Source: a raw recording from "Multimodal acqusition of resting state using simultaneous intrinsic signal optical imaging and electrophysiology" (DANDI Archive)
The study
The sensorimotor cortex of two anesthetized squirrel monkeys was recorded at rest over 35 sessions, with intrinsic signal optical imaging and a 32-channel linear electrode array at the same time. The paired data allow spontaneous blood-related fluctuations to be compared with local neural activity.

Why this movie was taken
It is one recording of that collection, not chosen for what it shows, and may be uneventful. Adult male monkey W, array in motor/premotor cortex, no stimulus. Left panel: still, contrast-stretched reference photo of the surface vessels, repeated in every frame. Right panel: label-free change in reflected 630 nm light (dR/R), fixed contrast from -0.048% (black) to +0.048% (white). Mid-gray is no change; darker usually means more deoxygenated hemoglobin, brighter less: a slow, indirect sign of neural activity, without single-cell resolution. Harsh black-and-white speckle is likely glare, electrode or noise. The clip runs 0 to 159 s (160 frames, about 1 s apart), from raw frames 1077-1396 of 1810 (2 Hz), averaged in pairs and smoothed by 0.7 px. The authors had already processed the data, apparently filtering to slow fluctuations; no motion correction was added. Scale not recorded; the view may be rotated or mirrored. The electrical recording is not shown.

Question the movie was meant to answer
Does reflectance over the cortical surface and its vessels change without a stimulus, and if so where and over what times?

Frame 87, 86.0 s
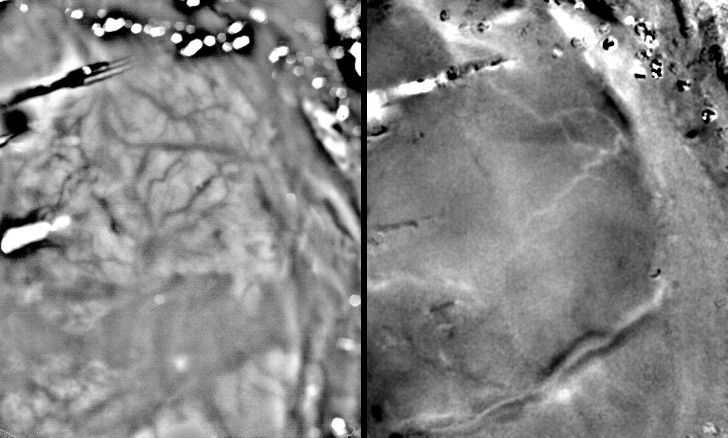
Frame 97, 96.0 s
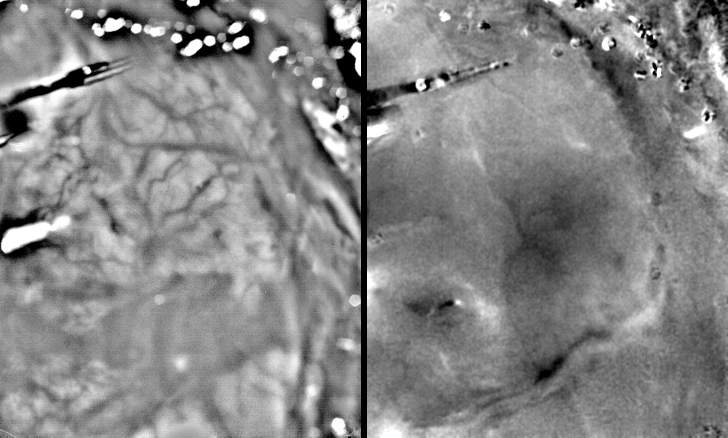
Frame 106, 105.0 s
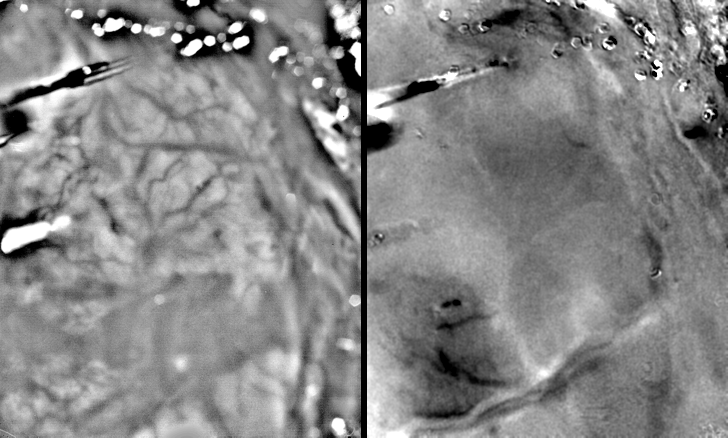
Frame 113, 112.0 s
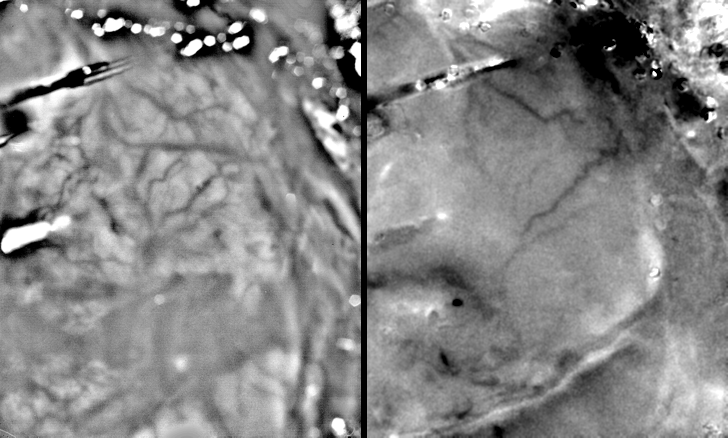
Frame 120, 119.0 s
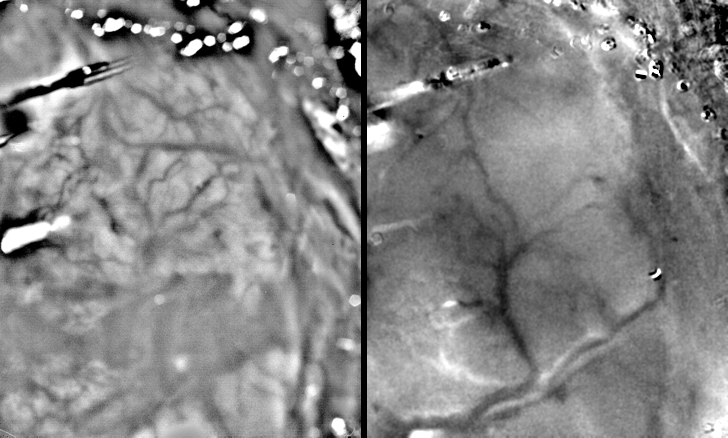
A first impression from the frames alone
Deoxygenation appears to cross the same bed twice along the same route. Seen: at 90 s the darkest tissue lies toward the margin, at 95-96 s in the middle of the bed, and by 99 s toward the trunk while the margin side is pale. At 122 s the darkest tissue is again at the margin, at 127 s nearer the lower vessel, and at 131 s a small patch with short branches by the trunk junction. The notes treat these as separate recoveries from the margin. Inference: one path used twice about 32 s apart could be a traveling vasomotor or metabolic wave, blood passing through a bed supplied at one end and drained at the other, or neighboring patches with fixed lags. The dark patch at 59-68 s did not start at the margin, so the route is not obligatory. Slow filtering can turn fixed lags into apparent motion.

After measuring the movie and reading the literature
Two dark spells took different brain-surface routes
A patch of darker, probably oxygen-poorer brain surface slid once across a small area beside a vessel, but the second dark spell 32 seconds later began as two separate spots and darkened mostly other tissue, so the two spells did not follow one shared path.

The question is whether a patch of probable deoxygenation crossed the same small bed of monkey motor/premotor cortex twice by one route, about 32 s apart. The cause of the darkening cannot be tested here, and the full recording, needed to settle direction, was not available.

The first crossing is visible and measurable. From 88 to 99 s mainly one dark patch slides from the craniotomy margin through the middle of the bed to the arc-shaped trunk. The kymograph shows an oblique band, and trough times fit a leftward plane with R2 0.66 at about 11 px/s.

The second is a different event. At 120-123 s two separate patches darken together, one at the upper margin and one near the long lower vessel. The margin patch fades by 125 s; the lower one drifts a short way toward the trunk junction. Along the first route this spell is nearly simultaneous, with the trunk slightly early. Trough times in the two spells are negatively correlated in 27 of 27 choices of outline, smoothing and window (-0.06 to -0.66), and the darkest tissue overlaps by 2-10%. A copied route would give clearly positive values. This does not mean that the second spell avoided the first: unrelated spells give such values 6-12% of the time. One point favours the first reader: the junction darkens last in both spells. But it darkens before the margin in the other three of five dark spells.

Does the bed have a preferred direction? Only one of five dark spells runs margin to trunk as a plane. Directions over 11 dark and bright spells have a resultant of 0.27. Surrogates that keep the spatial modes and spectra but give each mode independent timing are as planar and directional, and 56% of them contain a sweep as clean as the first spell. What looks like the same bed in two other recordings shows no preferred direction (0 of 2). The direction test finds an injected repeating wave when it dominates, but not at half of the variance, so a weak bias remains possible.

The best account is a handful of overlapping slow patches with independent timing, blended by filtering (power almost all below 0.11 Hz). That account is inferred; what is shown is different timing and different tissue. A real single front in the first spell is not excluded: one moving blob fits it about as well as two fixed ones (88.6% against 87.2%).

Local phase gradients and slow hemodynamic waves are already published in human cortex (PMC6099526) and anaesthetised rat (PMC12715225). The repeated route, which was the interesting claim, does not survive.

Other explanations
1. A true travelling hemodynamic wave in the first spell only: about 0.2. For: smooth centroid, oblique kymograph, such waves are published. Against: surrogates make equal sweeps in over half of runs; direction varies between spells.

2. One route, or one-way passage of blood from supply to drain, used twice: about 0.04. For: junction last in both. Against: timing negative in 27 of 27 analyses, overlap 2-10%, trunk not late in the second spell, junction first in 3 of 5 dark spells. A shared component under half of the variance is not excluded.

3. Neighbouring patches with fixed lags: under 0.05. The lag order changes among the five dark spells.

4. Temporal filtering, pair-averaging or excerpting: band-limiting below about 0.11 Hz can blend staggered patches into apparent motion and is part of the leading explanation. Averaging two 0.5 s frames and 0.7 px smoothing are far too small to make a 10 s, 90 px drift. Excerpting 320 of 1810 frames limits the direction count to 5 dark spells.

5. Motion, glare or saturation: unlikely in the bed interior (0.02% saturated; interior-only outline gives the same result). Light-dark edge pairs along the lower vessel may be motion, so the final dark spot at the junction is the least secure part.

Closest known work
Nearest opened: PMC6099526 (passages), human cortex during surgery: localized 0.1 Hz hemodynamic oscillations with continuous phase variation inside a region, mean 0.8 mm/s; the authors say it is unclear whether this has a direction. Same: local slow phase gradients and the same ambiguity. Differs: narrowband sustained oscillations in HbO/HbR; the passages read show no spell-by-spell route comparison.

PMC12715225 (opened at passages): anaesthetised rats; vasomotion near 0.1 Hz, in some animals a travelling wave along middle cerebral artery branches, proximal leading, 4.1-11.2 mm/s. Differs: here most power is at about 0.01-0.08 Hz, the patch is in tissue and no consistent direction is found.

PMC12159494 (not opened; abstract opening only): hemodynamic travelling waves in inflamed rat cortex. PMC11257831 (number from memory) and PMC3961585 could not be opened; leads only.

What is left as new: nothing of substance; a single sweep in one clip, no more than chance staggering gives.

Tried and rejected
Field-mean regression or subtraction: timing correlation -0.21 and -0.40. Three bed outlines, three smoothings, three windows: negative in 27 of 27. Reading the negative correlation as avoidance or reversal: rejected, within the surrogate range (12% and 6%). Whole-clip lag map: not above surrogates. The moving-Gaussian fit to the second spell, and one of its two fixed Gaussians, ran outside the bed, so those fits are not interpretable. Not runnable: full 1810 raw frames, electrophysiology. Same-bed matching elsewhere was by eye; 2.4% of bed pixels in rec_16217867 are saturated.

